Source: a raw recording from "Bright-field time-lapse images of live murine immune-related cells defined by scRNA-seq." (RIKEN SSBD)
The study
The depositors filmed single live mouse cells in bright field, then isolated each with an automated cell picker and assigned its type by single-cell RNA sequencing. One set covers three cell lines (T cell, leukemia, hematopoietic progenitor); the other covers primary peripheral blood mononuclear cells (CD4+ T, CD8+ T and B cells).

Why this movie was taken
It is one of many recordings in the blood-cell set, pairing a cell's appearance over time with its sequenced type; it was not chosen for any event and may be uneventful. It is centred on one primary CD8+ T cell; any other cell in view is of unknown type. Greyscale transmitted light, 20x objective, one focal plane; there is no fluorescent marker, and brightness is optical contrast that depends on focus. 30 frames, 1 min apart, 0 to 29 min. The field is 32 x 32 µm, enlarged 4x from 100 x 100 pixels (0.08 µm per pixel as shown), so fine detail is limited. The crop appears to be re-centred on the cell in each frame, so travel across the dish cannot be read. No treatment or control is recorded; medium, temperature and substrate are unknown.

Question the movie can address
What do this cell's outline, shape and internal texture look like over 29 min, and do they change?

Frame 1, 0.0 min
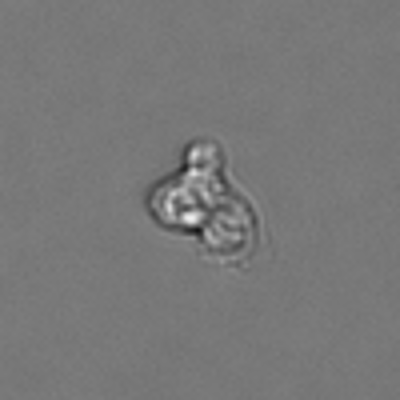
A CD8+ T cell is a small lymphocyte, mostly nucleus, wrapped in a thin layer of cytoplasm beneath a contractile actomyosin cortex. At rest in suspension such cells are usually round. When they become motile, actin polymerisation pushes out a broad front, while myosin II squeezes the rear into a knob called the uropod. This lets them crawl and probe surfaces in search of antigen. With no label, contrast here comes from refractive index and focus, so the movie can test whether the outline and texture hold steady or are remodelled over 29 min, but not which molecules act.

The cell is already far from round: it spans roughly 10 µm and is divided into a compact knob about 3 µm wide on a neck, a dense, granular main body, and a paler lobe set off by a sharp notch. A faint ruffled fringe borders the pale lobe on the side away from the knob, which suggests thin, spread membrane. The cell is therefore probably polarised, with the fringe as its leading edge and the knob as its uropod, though one frame cannot show direction. Blebbing, or a second small cell or fragment pressed against it, could also give this lobed outline; coming frames should help separate these.

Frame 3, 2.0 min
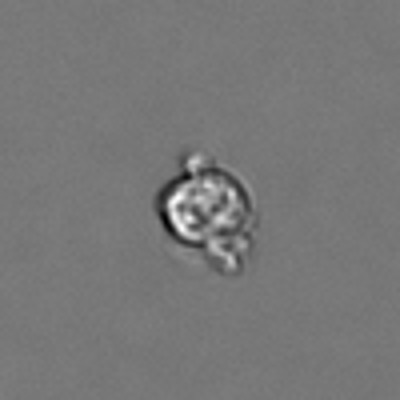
The cell has pulled its separate lobes into one rounded body while keeping active protrusion at one end, so its cortex is being remodelled within a minute. By 1 min the knob has thinned to a short stalk, and the opposite side has spread into a ragged, uneven margin with pointed corners. By 2 min the body is a near-round mass about 7 µm across, with a smaller knob still at the old site and a textured protrusion about 3 µm wide at the opposite end. This protrusion sits where the pale lobe was and is again set off from the body by a notch. The rim is sharper, as expected of a thicker, rounder cell, though a focus shift could add to this.

Probably actomyosin tension drew the main body together while actin kept building membrane folds at the front. The pale lobe merged into the broad margin at 1 min before a smaller protrusion returned, which argues against a second cell there. The persistent knob and opposite protrusion favour a stable front-rear axis, but blebbing remains possible and crawling is unproven.

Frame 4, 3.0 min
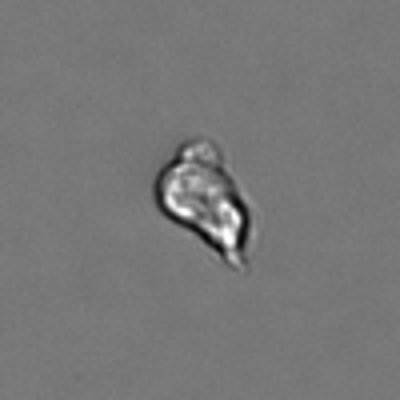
The T cell has stretched from a ball into a hand-mirror shape within one minute, about 11 µm long with the widest part of its body at the knob end and a taper at the other. The former knob has widened into a smooth, pale, rounded cap about 3 µm across. The folded protrusion opposite is gone, replaced by a narrowing neck that ends in a thin tip.

This reverses my earlier reading: the cap is now the better candidate for the leading edge and the tapered end for the uropod, unless polarity itself flipped. Probably actin growth, or pressure-driven blebbing, is expanding the cap while myosin II squeezes the opposite end. In crawling T cells the nucleus sits ahead of the uropod, which gathers organelles. The wide body and the bright, tightly rimmed neck fit that arrangement, although focus also affects this contrast. The thin tip could be a retraction fibre still stuck to the substrate, but the re-centred crop hides whether the cell is advancing.

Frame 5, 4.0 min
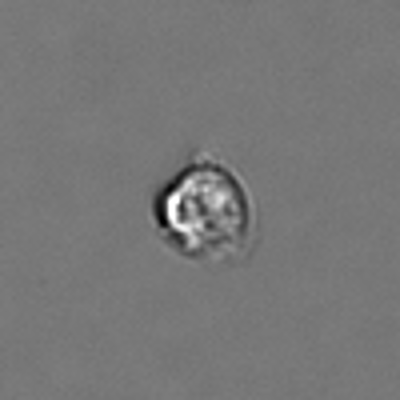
The T cell has collapsed its long axis within a minute, going from an 11 µm hand-mirror to a compact body about 8 µm across. The rounded cap has shrunk to a small tuft at the same pole, and the tapered neck and thin tip are gone. The former tail side now has a broad, pale, uneven margin, much like the ragged edge at 1 min.

A tail released from the substrate and pulled in by myosin II would shorten the cell this way, but so would cortical contraction without crawling. The pale margin is probably thin cytoplasm spread by new actin growth. This weakens my 3 min choice of the cap as the leading edge: the cap did not persist, and the opposite end is spreading again. The cell more likely has unstable polarity, alternating between stretching and rounding. The strong rim on one flank may mark a steeper, thicker edge, though cell tilt or focus could also produce it.

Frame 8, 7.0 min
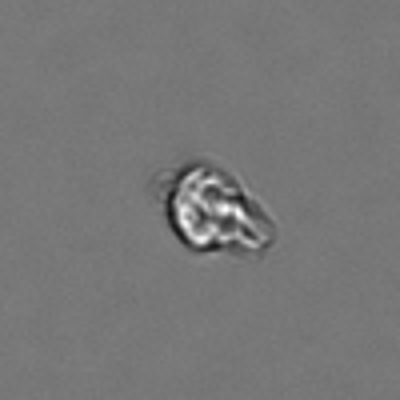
The T cell keeps rebuilding protrusions on the side opposite its knob, while the whole knob-to-protrusion axis swings by roughly 60°. At 5 min the knob regrows to about 2 µm, and a pointed flap juts from one corner of the opposite margin. By 6 min that flap has gone and a ragged fringe has appeared at the other corner; by 7 min it has extended into a ridged sheet about 4 µm long. The knob is then a faint tuft on the far side of the body.

Probably actin assembles competing folds along one broad front, one of which is withdrawn as another grows, as in lymphocytes that steer by lamellipodia. This weakens my 4 min idea of unstable polarity: the knob looks like a persistent, pulsating uropod, and the front explores from side to side. The swing could be a turn during crawling, or a loosely attached cell rotating. The changing internal texture may reflect organelles and nucleus shifting, or tilt and focus.

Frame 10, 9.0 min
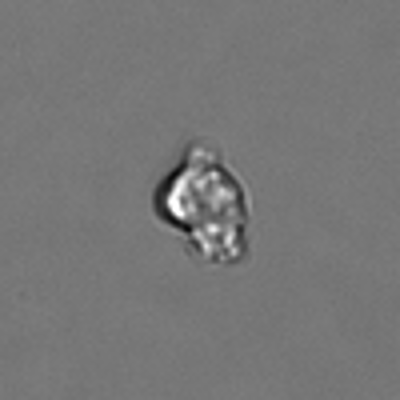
The T cell withdraws its ridged sheet, draws up into a teardrop and then pushes out a new broad protrusion on the same side, so growth and retraction alternate about once a minute. At 8 min the body is rounded on the knob side, about 7 µm across, but tapers opposite to a short point beside a nub, with a notch between them. By 9 min a blunt, granular lobe about 4 µm wide occupies that side and the cell is again about 10 µm long. The knob, only a faint tuft at 8 min, has regrown to about 2 µm at the opposite pole.

The knob has swung back by roughly 50°, to nearly where it lay at 5 min. The swing seen by 7 min was therefore not sustained, which looks more like rocking, or a brief turn, than lasting reorientation, and the two-ended organisation outlived it. Probably cortical contraction gathers the body before actin rebuilds the lobe. Which end leads is still unsettled: the bright spots in the lobe could be membrane folds at a front, or organelles gathered in a uropod. One flank now bulges with a heavy rim, perhaps where the nucleus makes the cell thick, though tilt or focus could exaggerate it.

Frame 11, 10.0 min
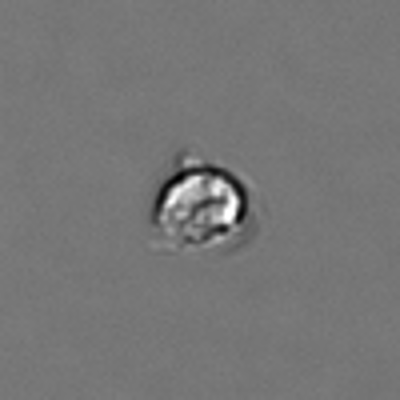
The T cell has pulled its granular lobe back into the body and flattened that side into a thin, wide fringe, contracting as it has repeatedly in the first ten minutes. The body is now a dome about 7.5 µm wide and 6.5 µm long, with a heavy rim arching around the knob side. Opposite, the rim gives way to an uneven edge with faint wisps of membrane beyond both corners. The knob has shrunk to a tuft about 1.5 µm wide but keeps its place, so the two-ended axis survives the contraction.

Probably cortical tension gathered the nucleus and cytoplasm into the thick dome while actin spread a thin sheet at the other side. That sheet makes the fringed side the better candidate for the front, and the lobe's bright spots at 9 min more likely folds than uropod organelles. Part of the faint fringe could be an out-of-focus halo. The new dark curved line inside may be a membrane fold or an indented nuclear edge.

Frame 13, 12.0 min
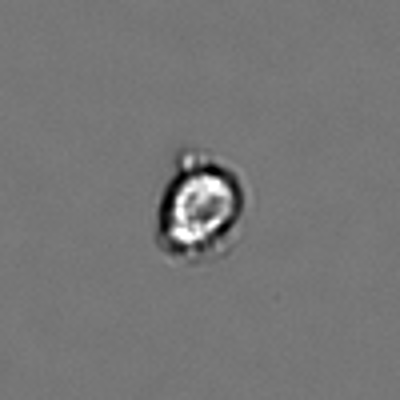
The T cell takes on an angular shape and then draws its edges into a compact, heavily rimmed oval, with its knob-to-fringe axis nearly unchanged. At 11 min it is a blunt triangle almost 8 µm across. Its fringed side is crossed by ridges, and a small flap about 1.5 µm long juts from one corner. By 12 min that flap is gone and the body is an oval about 6.5 by 7 µm. A heavy rim now nearly encircles it, including much of the formerly open front, where only small nubs and a faint fringe remain. The cell's footprint stays close to 56 µm² from 10 to 12 min, so its contents were rearranged within the same area and the cell neither spread nor shrank measurably.

Probably actin briefly raised folds along the front before cortical myosin II tension pulled the cytoplasm inward. A rounder, taller cell refracts light more strongly, which fits the bright ring around a darker centre, but a focus shift could produce much of it, so the centre cannot be called the nucleus. The curved line seen at 10 min has not persisted, favouring a transient fold over a stable nuclear indentation. The knob keeps its pole, now with a smaller bump beside it, supporting a persistent uropod.

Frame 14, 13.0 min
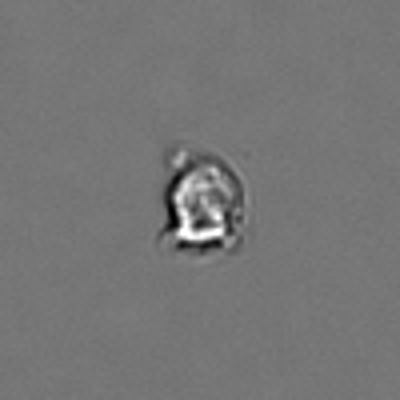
The T cell opens out of its compact ball into a bell shape, relaxing the dome while drawing up a new tight, straight edge on the side opposite the knob. That edge is about 4 µm long and heavily rimmed. Thin membrane flares beyond one of its corners, and small folds crowd the other corner and the adjoining flank.

An edge pulled straight between two flared corners suggests that the corners are holding to the substrate while cortical myosin II tension draws the margin between them taut, with actin raising folds at the corners. Adhesion cannot be seen directly, so a cell tilted on its side could look similar. The rim has faded over the dome's folded flank and the bright inner ring has broken into finer texture, probably because the cell flattened there, though focus may contribute.

The knob persists as a tilted stub about 1.5 µm long, but the bump beside it has gone, so that bump was transient and adds no support for a uropod.

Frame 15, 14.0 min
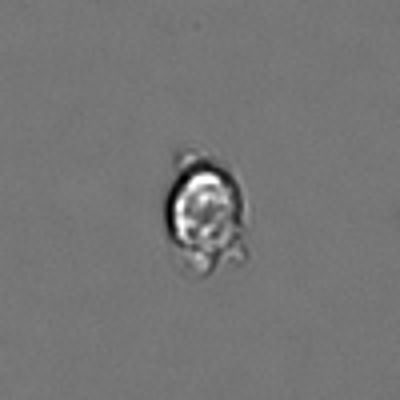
The T cell has replaced its taut straight edge with two small, separate protrusions and drawn the rest of its body into a smooth oval about 6.5 by 7 µm. A rounded lobe about 2 µm long now projects near the middle of the former edge. A smaller forked flap sits at the corner that was crowded with folds, while the flare at the other corner has gone.

Probably one corner let go or was withdrawn, relaxing the edge, and actin then pushed membrane out locally. The lobe could also be a pressure-driven bleb, which one-minute sampling cannot rule out. The loss of the edge within a minute means that any anchorage I inferred at 13 min was brief at best.

The heavy rim again arches around the knob side and thins at the protrusions, as at 10 min, which fits a thick body with thin cytoplasm in front, though focus contributes. The knob is now a low tuft at the same pole, so the two-ended axis persists.

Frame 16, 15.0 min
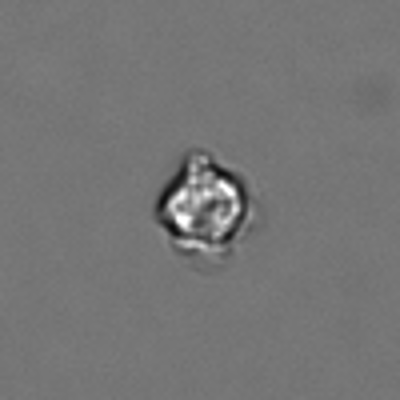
The T cell has drawn in its lobe and forked flap and refilled its knob, so both poles were rebuilt within a minute along nearly the same axis. The knob has grown from a low tuft into a granular stub almost 2 µm wide on a cone-shaped neck. The heavy rim, which ran beneath the tuft at 14 min, now opens at the neck, and a trail of small bright spots runs from the stub into the body.

That continuity suggests that cytoplasm, perhaps with organelles, was squeezed into the knob by myosin II, which strengthens the uropod reading. The spots could instead be folds of surface membrane, and a focus change could alter the rim.

At the opposite side, a narrow bright band and a faint fringe about 4.5 µm wide remain, probably thin membrane. The body has widened to just over 7 µm and shortened along its axis, with one flank drawn to a blunt point, so the cortex is being reshaped as well as the two ends.

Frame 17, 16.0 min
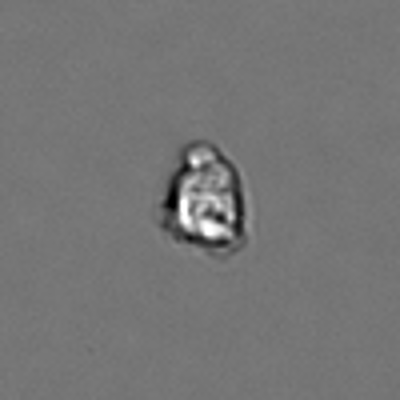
The T cell narrows across its flanks and lengthens along the knob-to-front axis, reversing the squat shape of a minute earlier. The main body has gone from just over 7 µm wide to about 5.5 µm, while total length has grown to nearly 9 µm. The granular stub and its neck have become a smooth, rounded cap about 2.5 µm wide, with almost straight flanks running down from it.

Probably cortical myosin II tension drew the flanks in and pushed cytoplasm toward the poles, inflating the cap much as at 3 min. The trail of spots has not persisted, so it gives less support than I suggested for organelles being squeezed into a uropod; a pressure-driven bulge fits equally well.

At the opposite side, the wide fringe has been withdrawn to a small one at one corner, while a ragged flap projects from the other, so probing again shifts to the corners. The new transverse line and bright patch inside may be folds or shifted contents, though focus or tilt could contribute.

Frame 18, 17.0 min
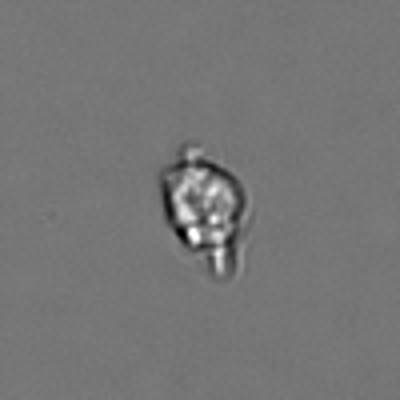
The T cell empties its rounded cap back into the body and extends a straight, finger-like process from the opposite side, so the two poles change in opposite directions within a minute. The cap has shrunk to a tuft just over 1 µm wide, and the body has rounded to nearly 7 µm across. The finger, about 2.5 µm long, arises at the corner that carried only a small fringe, while the ragged flap at the other corner has gone.

The cap's rapid inflation and collapse fit cytoplasm pushed in and out by cortical pressure around a smaller, lasting knob. The finger's parallel sides and narrow bright core fit an actin-supported process or a membrane fold seen edge-on better than a rounded bleb. It could also be a tether left attached as the body contracted away, which the re-centred crop cannot exclude. The inner line and large bright patch have broken into scattered spots, so they were probably folds or shifting contents rather than fixed structures, though focus may contribute.

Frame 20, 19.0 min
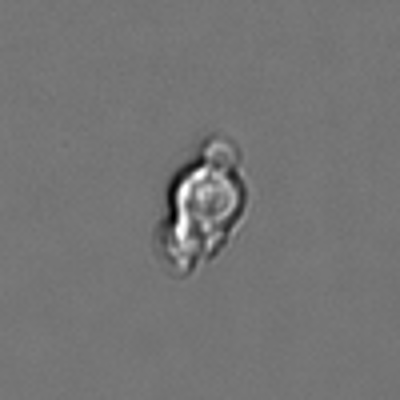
The T cell withdraws its finger, then stretches again with both poles enlarging together, in a cycle of contraction and extension. By 18 min the finger is gone; a broad, folded margin with a dark pocket and a bright corner fold replaces it, while the knob is a barely visible tuft. By 19 min the cell is about 11 µm long, the knob is a rounded cap roughly 2.5 µm wide, and a deep cleft splits the opposite side into a larger fringed lobe and a short flap.

Probably cortical tension squeezed cytoplasm into the cap while actin built two competing protrusions at the front. The finger's quick replacement by folds fits a ridge or fold better than a lasting tether. The knob also swung about 30° around the body, so the axis turned, or the cell rolled.

A round outline about 4 µm across now shows inside. It could be the nucleus, packed into the wide part beside the cap, but a focus change could produce a similar ring.

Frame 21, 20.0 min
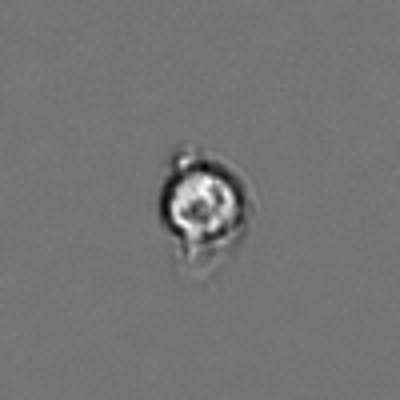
The T cell has contracted from its 11 µm stretched form into an almost circular body about 6.5 µm across, emptying both poles within a minute. The cap has shrunk to a bright knob about 1 µm wide, and the cleft lobes have been reduced to a short, narrow stalk. The footprint falls only from about 62 to 56 µm², so the cell mostly changed shape and lost little area.

Probably myosin II tension across the whole cortex gathered the cytoplasm into a thick ball. The heavy rim fits that thickness and opens only at the stalk, where cell contents still seem continuous with the protrusion. A very faint veil reaches roughly 3 µm beyond the body on this side. It could be a thin lamella, but the background grain has begun to weaken as it does when two exposures are averaged, so a faint, displaced second image of the cell (up to about a tenth of the signal here) explains it equally well.

The knob has swung back by roughly 40°, so the turn at 19 min was not sustained and looks more like rocking or rolling than steering. The round inner outline has broken into dark patches, which weakens its identification as the nucleus.

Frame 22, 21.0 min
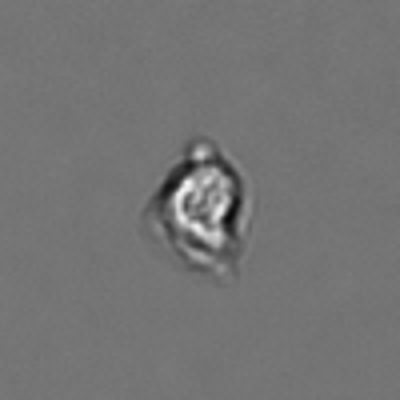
The T cell has stretched out of its ball within a minute, refilling the knob and extending again on the opposite side. It is about 11 µm long. The knob is now a smooth, rounded cap about 2 µm wide, and the dense granular body tapers away from it toward one front corner. Probably cortical tension eased on this side and let cytoplasm flow in; the cell could also have tilted.

Beyond the body lies a band with a ridge running parallel to the body's edge and ending in a small tip, and a faint flare borders the flank at the other corner. Either could be thin membrane raised by actin. However, roughly a fifth of this image now seems to come from a second exposure of the moving cell, and a displaced copy of the body's own edge would also run parallel to it. The band therefore does not show that the veil at 20 min was real membrane, and the larger apparent footprint may be inflated in the same way.

The knob has swung by only about 20°, so the two-ended axis outlasted another full rounding. The interior is finer-textured, with no clear nuclear outline.

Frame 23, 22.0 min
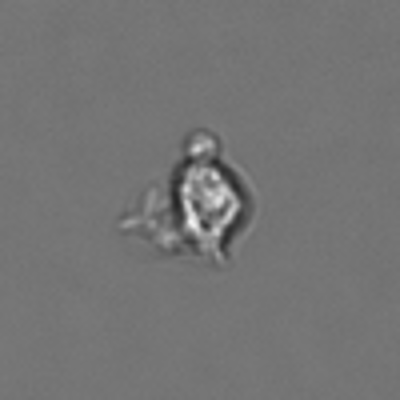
The T cell shows a wide, thin fan to one side, at the front corner that carried only a faint flare at 21 min. The fan reaches about 4 µm beyond the body and carries two narrow, diverging ridges, each nearly 2 µm long. Probably actin extended a lamella, with the ridges as ribs or upright folds; a sheet left attached while the body shifted away could look similar.

About a third of this image appears to come from a second exposure of the moving cell. The fan was probably present in at least one exposure, but its pale look cannot be used to judge how thin it was, and its distance from the body may be exaggerated by travel between the two.

The granular body tapers to a short, narrow tip at the other front corner. At the opposite pole, the cap has swollen from about 2 to almost 3 µm on a distinct neck, which fits cortical tension pushing cytoplasm into it. The cap has hardly moved, so the knob pole stayed put whatever the fan was doing.

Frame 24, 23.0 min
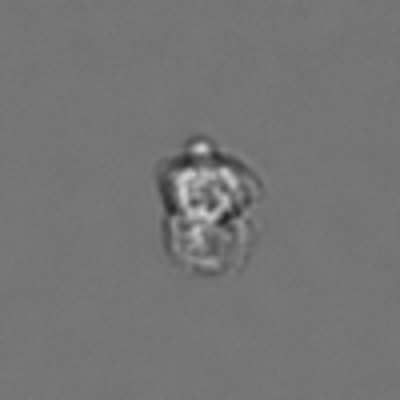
The T cell keeps a bright knob at the same pole, partly emptied from the larger cap, while a broad, pale lobe about 6 µm wide and 4.5 µm long appears directly opposite. The lobe cannot be taken at face value as a new front. Two exposures of the cell now seem to be mixed almost equally, and a round cell that moved a few micrometres between them would look like a dense body joined at a waist to a paler, see-through one. The faint parallel edges along one side are what doubled outlines would give.

A real actin-driven front, or a large pressure-driven bulge, may still lie within the lobe, because this cell has protruded from that side throughout. Its outline, thickness and contents cannot be read here, and the waist does not show where the nucleus sits. The lobe also resembles the pale, notched-off lobe at 0 min, but that was a single clean image, so the likeness does not show a recurring protrusive state.

The two ridges seen at 22 min are gone. What is secure is that the knob has kept its pole for another minute.

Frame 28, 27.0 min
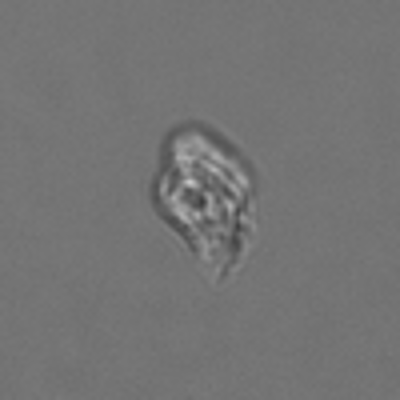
The T cell keeps a recognisable knob until at least 26 min and then appears in its longest, flattest form so far at 27 min. Little can be said about the minutes between, because two exposures of the moving cell are mixed nearly equally at 24 and 25 min and about two to one at 26 min. The scalloped margin at 24 min, the pale side lobe at 25 min and the ragged end at 26 min may each be real protrusions, displaced second images, or both. The knob itself moves from one shoulder of the body at 24 min toward the other by 26 min, continuing its earlier rocking.

By 27 min one exposure again supplies about four fifths of the image. The knob pole is a broad, smooth dome that merges with the body, and the opposite end tapers to a thin tip about 12 µm away. Probably cortical tension eased around the neck, letting cytoplasm fill that pole. This weakens my fixed-uropod reading, although the remaining second image may lengthen and smooth the dome. The fine parallel lines along one flank are as likely doubled edges as membrane folds. Contrast is lower than this mixing alone explains, so the cell probably also thinned or left the focal plane. The dark inner spot cannot be identified.

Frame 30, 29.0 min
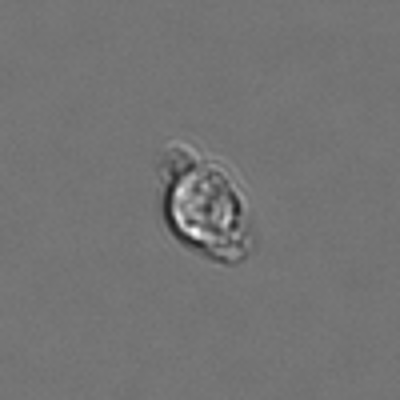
The T cell ends the recording by gathering its dense contents into a compact body while keeping thin protrusions at both ends. By 28 min the smooth dome has given way to a pale, rounded flap about 3 µm wide that continues along one flank as a thin margin. The tapered tip opposite has become a small folded lobe. By 29 min the body is an oval about 6 by 7 µm, the flank margin has narrowed to a faint fringe, and a notch sets the flap apart.

Probably cortical tension drew nucleus and cytoplasm together, leaving sheet-like membrane that actin may support. These are again nearly single exposures, so both protrusions are more trustworthy than those of the preceding minutes. The sharper, heavier rim at 29 min fits a thicker body, though refocusing probably contributes.

The tip's rapid replacement argues against a lasting tail, and a thin flap at the knob pole weakens my fixed-uropod reading, so that pole is better called a recurring protrusion site. Over 29 min the outline never settled, which fits a living, actively remodelling cell. The band of double exposure swept across the field from about 18 to 29 min, as if the cell crossed an overlap between image tiles at roughly 9 µm/min toward the side opposite the knob. Crawling would fit, but passive drift would too.

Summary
A CD8+ T cell is mostly nucleus inside a thin, contractile cortex. In lymphocytes generally, actin growth extends membrane at the front, while myosin II contracts the rear into a uropod (PMC3619129); no molecule was seen here, so both roles are inferred. This cell alternated irregularly between compact and stretched forms, often within a minute. It was lobed at 0 min, rounded at 2 min, about 11 µm long at 3 min, a teardrop at 8 min, compact again at 12 min, stretched at 19 min and a 6.5 µm ball at 20 min. Through these first 20 min its footprint stayed near 58 µm², varying by about 4%, so it mostly rearranged itself within a constant area.

A small knob kept returning within one quarter of the outline, inflating into a cap (3, 16, 19, 22 min) and emptying again. It rocked to one side by about 60° and back between 5 and 9 min. The opposite side built and withdrew fringes, flaps and a finger (17 min).

From about 20 to 28 min the frames behave as two exposures averaged together, almost equally at 23 to 25 min, so the veil, pale lobes and doubled edges of that period are not reliable anatomy. At 28 and 29 min, nearly single again, the cell was a compact body with a thin protrusion at each end.

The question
The movie answers clearly for outline and shape up to 20 min and again at the end: both changed throughout and never settled. The cell was knobbed and lobed at 0 min, two-ended at 9 min, squat with a fringe at 15 min, almost circular at 20 min, and oval with a protrusion at each end at 29 min. Its length-to-width ratio averaged about 1.3 up to 20 min, against 1.1 for three other CD8+ T cells of the set. Those stayed mostly round with brief or slight changes, so this cell is unusually active among the few compared.

It answers only partly for internal texture. Granules, bright patches and dark spots rearranged, and the ring-like look at 12 and 20 min accompanied rounding, but thickness, tilt and focus also alter these. Equally round cells elsewhere in the set have bright or dark rims, so rim strength is a weak guide to thickness. The nucleus was never securely identified.

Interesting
1. The knob pole may trail a moving cell. The band of double exposure swept across the field from about 18 to 29 min, as expected if the cell crossed a 100 µm overlap between image tiles at about 9 µm/min, away from the knob. This fits a uropod at the rear of a crawling cell. Confidence is low, because two mostly round cells in other movies moved the same way at 6 to 7 µm/min, so flow or stage drift is possible, and the knob became a dome and then a flap at the end. Uncropped movies with neighbours as drift markers, and labels for myosin II and ERM proteins, would separate these.

2. Cap filling and body shape seemed linked: the cap grew as the flanks narrowed at 16 min and emptied as the body rounded at 17 and 20 min. Cytoplasm may be pumped between compartments. Confidence is low, since this rests on a few frames and height is unseen. Volume imaging every few seconds, with and without myosin inhibition, would test this.

3. Shape changed greatly while footprint hardly did. A cortex that redistributes contents without spreading would suit a weakly attached cell, though projected area says nothing of height. Confidence is moderate for the constancy and low for the cause. Interference reflection imaging of the contact area, with a membrane label, would show whether adhesion limits spreading.

